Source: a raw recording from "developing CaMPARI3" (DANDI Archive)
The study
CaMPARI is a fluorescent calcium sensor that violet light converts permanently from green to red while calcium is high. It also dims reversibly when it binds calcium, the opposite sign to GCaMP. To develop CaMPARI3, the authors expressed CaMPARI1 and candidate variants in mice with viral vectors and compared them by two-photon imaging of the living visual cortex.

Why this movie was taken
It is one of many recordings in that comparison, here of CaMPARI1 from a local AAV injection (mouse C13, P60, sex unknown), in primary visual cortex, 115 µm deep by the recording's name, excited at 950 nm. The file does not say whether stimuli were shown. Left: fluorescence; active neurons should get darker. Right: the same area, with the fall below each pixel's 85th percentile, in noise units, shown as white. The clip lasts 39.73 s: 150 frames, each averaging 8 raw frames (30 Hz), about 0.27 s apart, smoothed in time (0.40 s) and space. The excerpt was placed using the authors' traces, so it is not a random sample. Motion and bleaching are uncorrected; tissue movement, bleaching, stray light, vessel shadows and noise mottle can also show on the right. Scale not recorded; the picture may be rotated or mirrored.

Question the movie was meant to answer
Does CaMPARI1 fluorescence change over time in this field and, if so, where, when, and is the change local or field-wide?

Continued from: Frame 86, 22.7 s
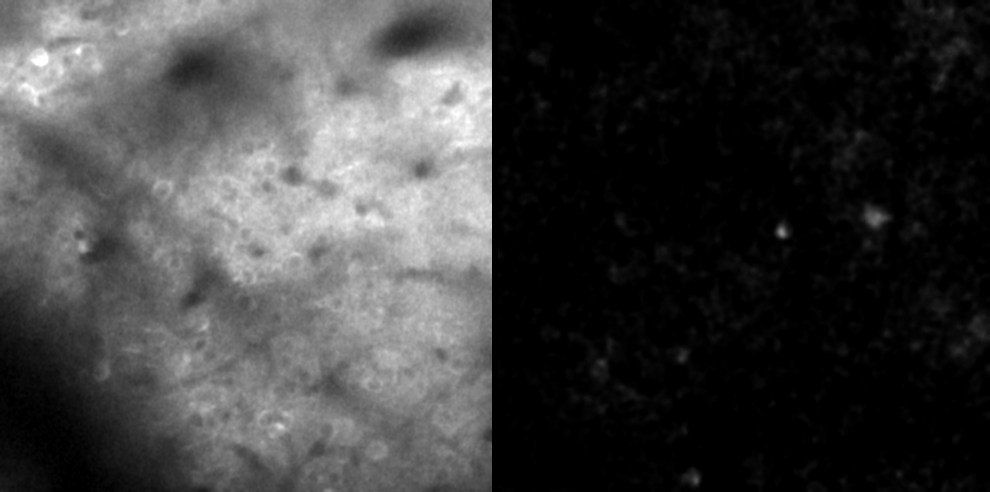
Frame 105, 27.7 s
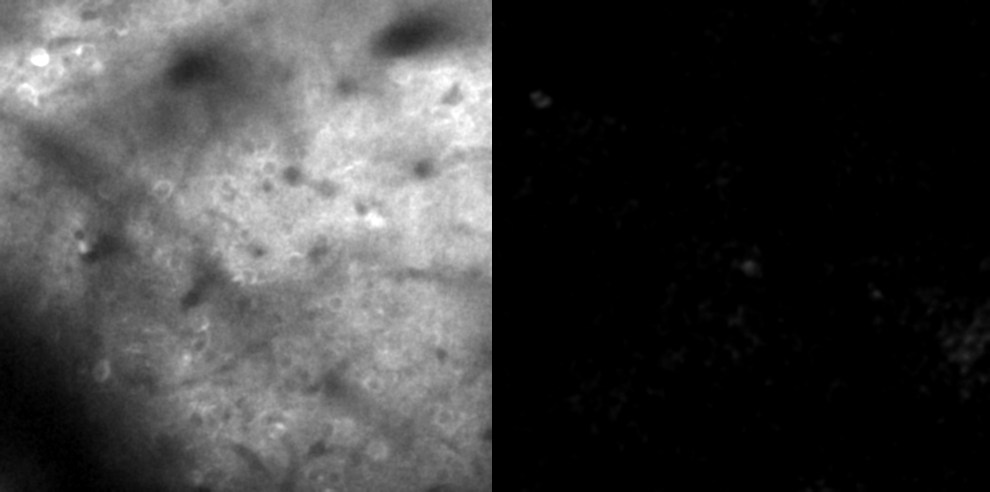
The network settles to its brightest, calmest state of the clip so far, and against this quiet background a few scattered neurons probably fire almost together. CaMPARI1 brightens across the neuropil until about 24.3 s, roughly 2% above the earlier rest near 15 s, and the neuron in the bright neuropil completes its recovery by then, strengthening firing over a depth shift. The edge site is quiet by 24.3 s too. The small central cell only half recovers by 24 s, dims again to about 10% at 24.8 s, as a second, weaker burst would produce, and is faint by 26.1 s.

Between about 24.5 and 25.3 s four other sites begin to dim, and all peak near 26 s at 9–11%. One is the second cell of the bright cluster, already dimmed at 18 s, which becomes ring-like by 27.7 s as expected of cytoplasmic sensor; one lies among the ring-shaped somata and had dimmed in both earlier episodes; two are elsewhere in the neuropil. Their near-common onset suggests a shared drive to a sparse set of cells, though different decay times, fast among the rings and slower elsewhere, show that each follows its own course. The field dims by only about 1% meanwhile.

A diffuse patch near the field edge strengthens slowly from 24.3 s, perhaps neuropil activity or drift.

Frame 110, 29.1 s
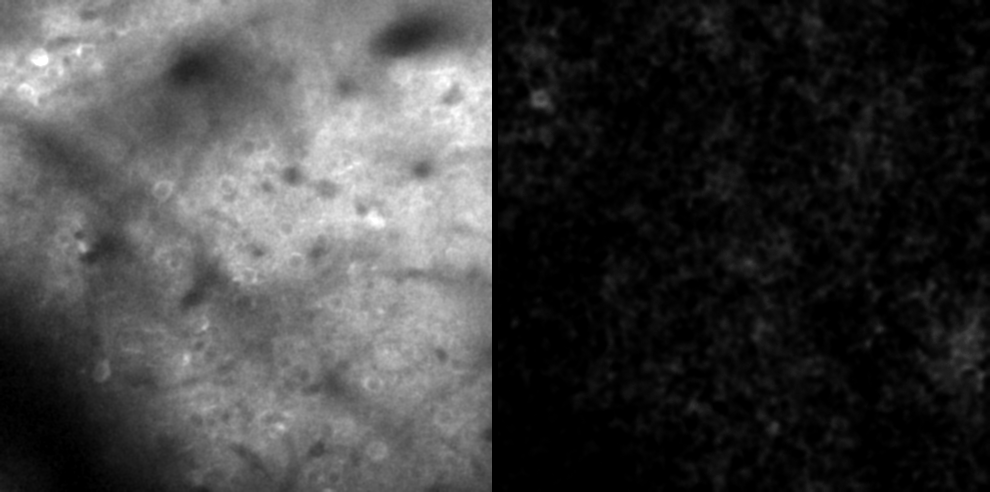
The network leaves rest for a third time, as a weak calcium rise or something resembling one spreads through the neuropil. CaMPARI1 dims as a faint mottling from about 28.0 s, which builds steadily to nearly field-wide by 29.1 s. Earlier hazes began near 4.5 and 16.3 s, so the spacing is close to 12 s. In other recordings of this comparison, from this and other mice, similar dips tend to fall at the same point of a 12 s cycle counted from the start of recording. Such locking points to something timed by the experiment. A stimulus is the likeliest candidate: a related study imaged CaMPARI in this cortex at 950 nm with 4 s of drifting grating and 8 s of blank screen [PMC6202339], although this file does not say what was shown. Visual drive onto many dendrites and axons would then dim them together. Spontaneous vasomotion, which peaks near 0.1 Hz in mouse cortex [PMC12361817], would not keep time with the recording, but a blood-volume response evoked by the stimulus still could contribute.

Several ring-shaped somata become slightly crisper meanwhile, so defocus is not an obvious cause. No soma clearly starts firing. The ring-like cell beside the bright cluster weakens slowly, probably clearing calcium, and the spot among the ring-shaped somata barely stands out from the haze. The edge patch strengthens and then partly merges with the general dimming, so it offers little evidence of separate local activity.

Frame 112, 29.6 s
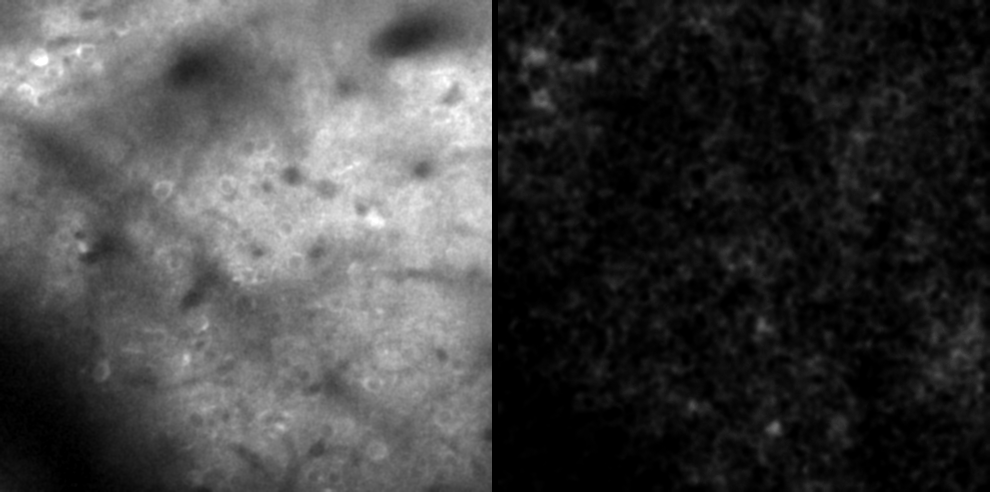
The weak third calcium rise keeps building and may now be drawing in individual neurons. The CaMPARI1 mottling thickens over most of the field, while the spot among the ring-shaped somata, which barely stood out at 29.1 s, strengthens steadily to become compact and soma-sized by 29.6 s. A smaller spot in the neuropil between it and the field's centre also appears by 29.3 s and strengthens. In the bright cluster, faint dimming begins around the brightest cell and at a neighbour. Shared synaptic drive bringing some cells to threshold could produce this order, haze first and then somata; in the second episode the cluster's cells also followed the haze, although the filled neuron dimmed together with it.

The ring-shaped somata keep about the same crispness over this half second, so a general loss of focus is not the obvious cause. The filled neuron in the bright neuropil, which dimmed strongly last time, stays bright, so neither uniform defocus nor recruitment of the same whole set of cells fits well. If a visual stimulus drives these episodes, a different direction or pattern each time could select different cells, but that is a guess. The ring-like cell beside the cluster persists, and the edge patch becomes more diffuse.

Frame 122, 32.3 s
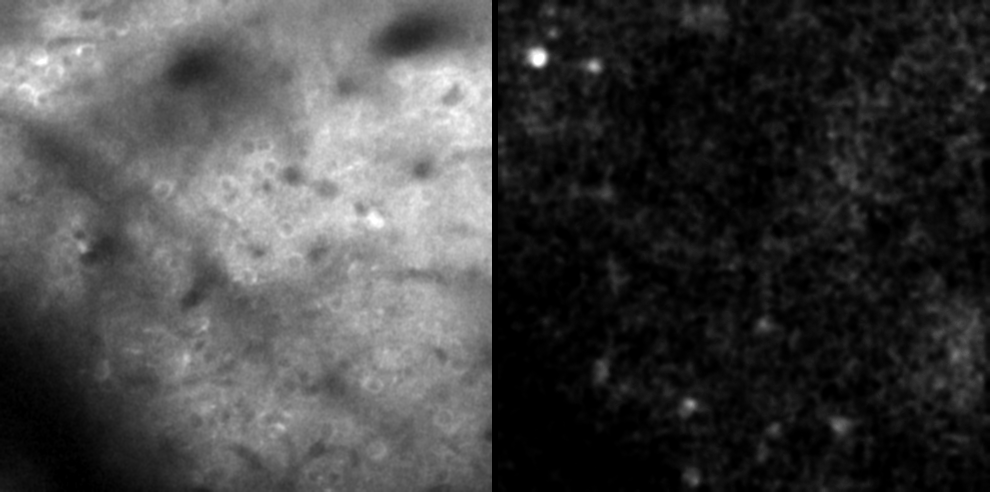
The third episode now looks like individual neurons firing at different times, without much further growth of the neuropil haze. The bright cluster's brightest cell loses CaMPARI1 fluorescence quickly until about 30.4 s, holds near 5% down, and dims again from about 31.7 s to nearly 8% at 32.3 s, as two successive bouts of spiking would produce. One neighbour strengthens more slowly, while another, the ring-like cell already dimmed at 26 s, peaks around 30.1–30.4 s and fades.

Elsewhere, the spot among the ring-shaped somata, which strengthened by 29.6 s, weakens after 30.4 s, and the smaller one toward the field's centre fades modestly after 30.9 s. A ring-shaped cell near the dark corner dims by 30.4 s and holds, and two other soma-sized sites become prominent by 31.7–32.3 s. Opposite changes in nearby cells favour separate calcium rises over one shared movement, though a repeated depth shift could still darken the same bright cell. The filled neuron in the bright neuropil stays bright. The diffuse edge patch strengthens again, from neuropil activity or drift.

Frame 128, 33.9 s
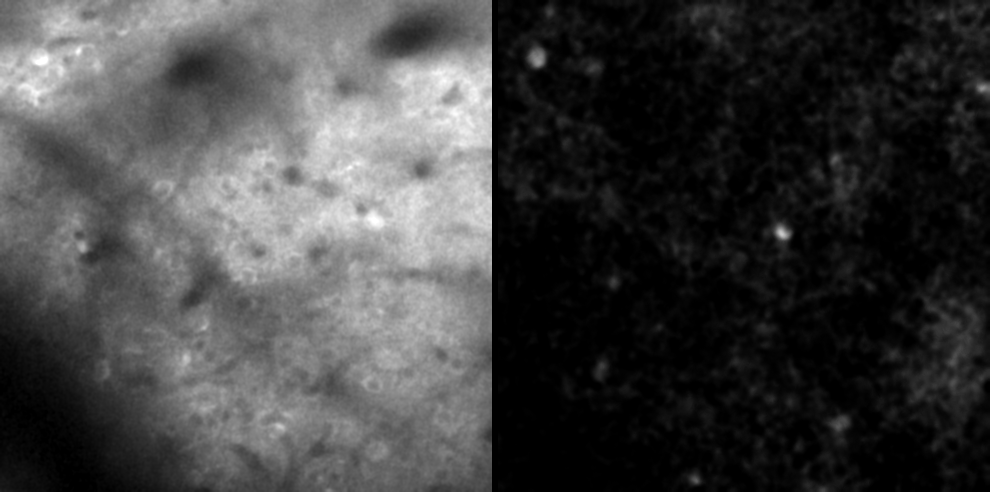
Most of the network is now probably clearing calcium, while one site in the bright neuropil switches on again. CaMPARI1 brightens over most of the neuropil after about 33.1 s, thinning the haze. The cluster's brightest cell is clearly recovering by 33.9 s, while its neighbour fades too. The two soma-sized sites from the last note also part ways: one is nearly gone by 33.1 s, the other only weakens.

Against this recovery, a compact spot on a small ring-shaped cell of the bright neuropil, absent at 32.8 s, appears by 33.1 s, strengthens sharply by 33.3 s and holds. It is the same small cell that dimmed at 22–25 s, so its calcium has probably risen repeatedly. A burst of spikes in a small soma, or calcium entry into part of one, fits this fast local onset better than a shared focus change. A site at the field edge dims from 32.5 s, is strongest near 33.3 s and weakens slightly by 33.9 s, though movement across the border could mimic that. The diffuse edge patch outlasts the haze, so it is probably separate neuropil activity or drift.

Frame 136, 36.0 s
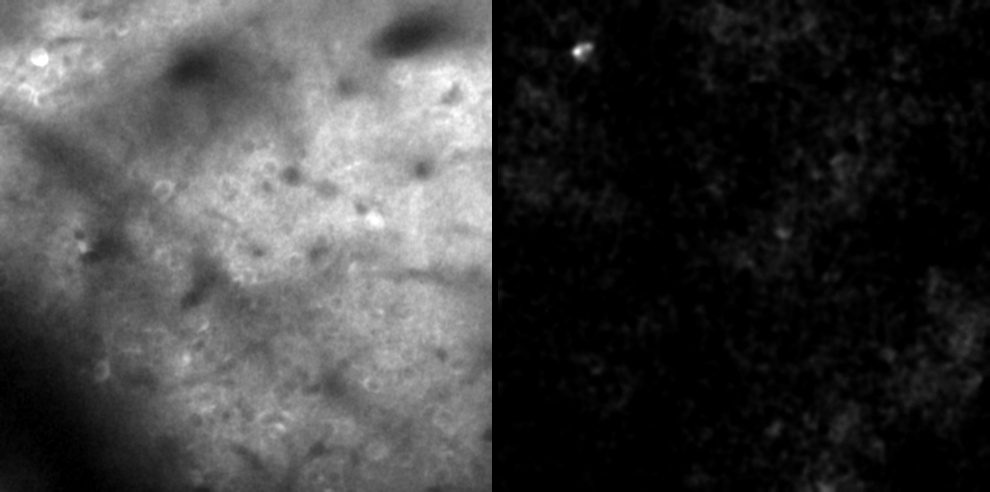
The third episode is ending, with calcium probably clearing from most neurons and neuropil, while one more cell in the bright cluster fires. The cluster's brightest cell regains its CaMPARI1 fluorescence by 34.9 s, having recovered half of its loss about 1.4 s after its deepest point. That is close to its pace in the first episode, when the dimming was deeper and so took longer to vanish, as expected if removal and sensor release set the speed. The ring-shaped cell near the dark corner and the site near the field edge also recover by then, and the haze and diffuse edge patch thin.

The small cell in the bright neuropil stays dimmed until about 34.9 s, then loses most of its dimming by 35.7 s. Its quick onset, hold and local recovery strengthen firing or local calcium entry over drift.

The ring-shaped cell on the cluster's flank, which was recovering when the clip began, starts to dim faintly at 35.2 s, strongly by 35.7 s and slightly more by 36.0 s, to about 18% below its bright level. Its brightest neighbour stays bright, so a burst of spikes fits better than shared defocus, and sideways movement is far too small to explain it.

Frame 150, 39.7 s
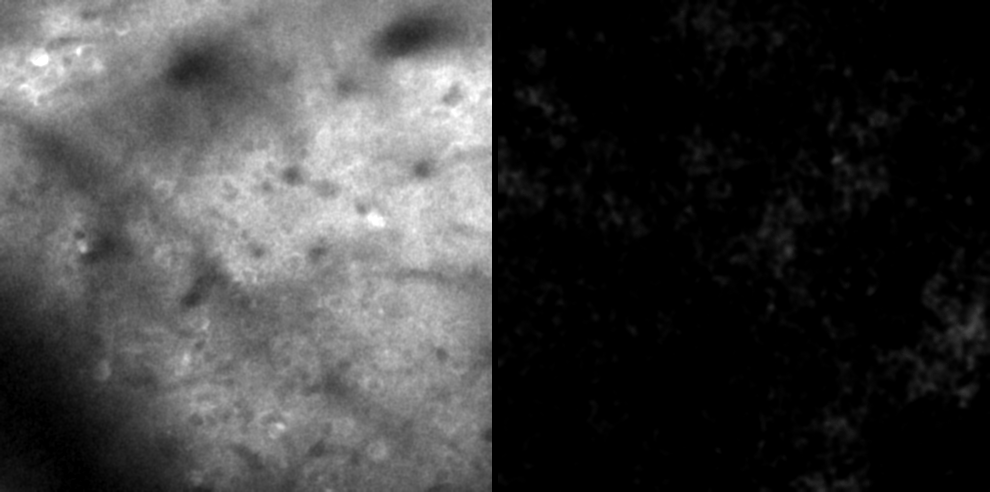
The network ends close to rest, as the last active neuron probably clears its calcium. The ring-shaped cell on the cluster's flank regains CaMPARI1 fluorescence quickly from 36.0 to 37.3 s, keeps a trace at 37.9 s and is nearly recovered by 38.4 s, while the brightest cell beside it stays bright. Its rise within about a second and recovery over about two fit a short burst of spikes. The small site in the bright neuropil also loses its compact residue by about 37.9 s.

Some ring-shaped somata look blurrier by 39.7 s, yet no compact dimming appears, so a small depth shift alone does not readily mimic the earlier events, though a larger or local one could. The edge patch persists, part of a stepwise loss of about 5% over the clip, more like drift than neuropil activity.

Over the clip, CaMPARI1 fluorescence does change: reversible, soma-sized dimmings of about 8–25% are probably firing, some shared in time and some not. The three field-wide hazes of 4–5% keep a 12 s rhythm that other recordings of this comparison, from other mice, share in step with the recording clock. They are therefore probably timed by the experiment, most likely by a visual stimulus, although how much of each is calcium and how much blood volume remains open.

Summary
In cortical neurons, spikes and synaptic input let calcium in and pumps and exchangers remove it; CaMPARI1 dims while it binds calcium and brightens on release. Here the whole field passed through three dimmings of about 4–5%, beginning near 4.5, 16.3 and 28 s and fading over several seconds. Within and between them, individual neurons probably fired. The brightest cell of the bright cluster was recovering at the start, dimmed from about 5.5 s to a deepest point near 8.3 s, had recovered by 14.1 s, and dimmed again around 17–22 s and 30–35 s. The filled neuron in the bright neuropil dimmed briefly and weakly near 8.3 s, strongly (18–20%) from 16.3 s to beyond 21 s, was bright again by 24.3 s, and stayed bright during the third episode. A small ring-shaped cell in the central neuropil dimmed at 22–23, 25 and 33–35 s. Four other sites dimmed almost together near 26 s, and a ring-shaped cell on the cluster's flank at 35.2–38.4 s. By 39.7 s the network looked near rest, apart from a diffuse patch near one edge, more likely drift than activity.

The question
Largely answered. CaMPARI1 fluorescence does change, both locally and field-wide. The clearest changes are local, soma-sized, reversible dimmings of about 8–25%, with onsets and recoveries that differ between nearby cells; sideways tissue movement was too small to cause them, so firing is the best explanation, with local depth shifts not excluded. At 20.0 s the filled neuron is about 17% down; at 24.3, 29.1 and 39.7 s it is bright. The field-wide change is weaker, roughly proportional to local brightness, so added stray light does not explain it, and it is present in vessel shadows too. It recurs every 12 s, in step with the recording clock and with other recordings from other mice, so it is probably timed by the experiment rather than spontaneous. Neural drive and an evoked blood-volume change remain hard to separate. No electrical recording or stated stimulus allows proof of spiking.

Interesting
1. The hazes fit a 12 s cycle shared with other recordings of this comparison. A related study used 4 s of drifting grating and 8 s of blank screen with CaMPARI at 950 nm [PMC6202339]; another from the field used 4 s gratings with 4 or 8 s of gray [PMC9871923]. Confidence is high for the rhythm, moderate that a visual stimulus caused it. Spontaneous vasomotion near 0.1 Hz [PMC12361817] would not keep this timing. Test: align the traces to a stimulus log, and record a calcium-insensitive fluorophore and vessel diameter.

2. The active set changed between episodes: the cluster's brightest cell dimmed in all three, the filled neuron strongly only in the second. If each episode was a different grating direction, this could be direction tuning. Confidence is moderate for the pattern, low for the cause. Some cells also fired between episodes, near 22, 25 and 35 s. Test: compare repeats of each direction.

3. Strong dimming was not confined to the two bright, filled somata: the small ring-shaped cell, the flank cell and the edge site reached 18–25%. Heavy expression is therefore not needed for a large response. The brightest cell reaches the display limit, so its true depth is underestimated. The filled neuron's side streak (20.3–20.8 s) may be a dendrite, with low confidence. Test: nucleus-excluded sensor with simultaneous cell-attached recording.

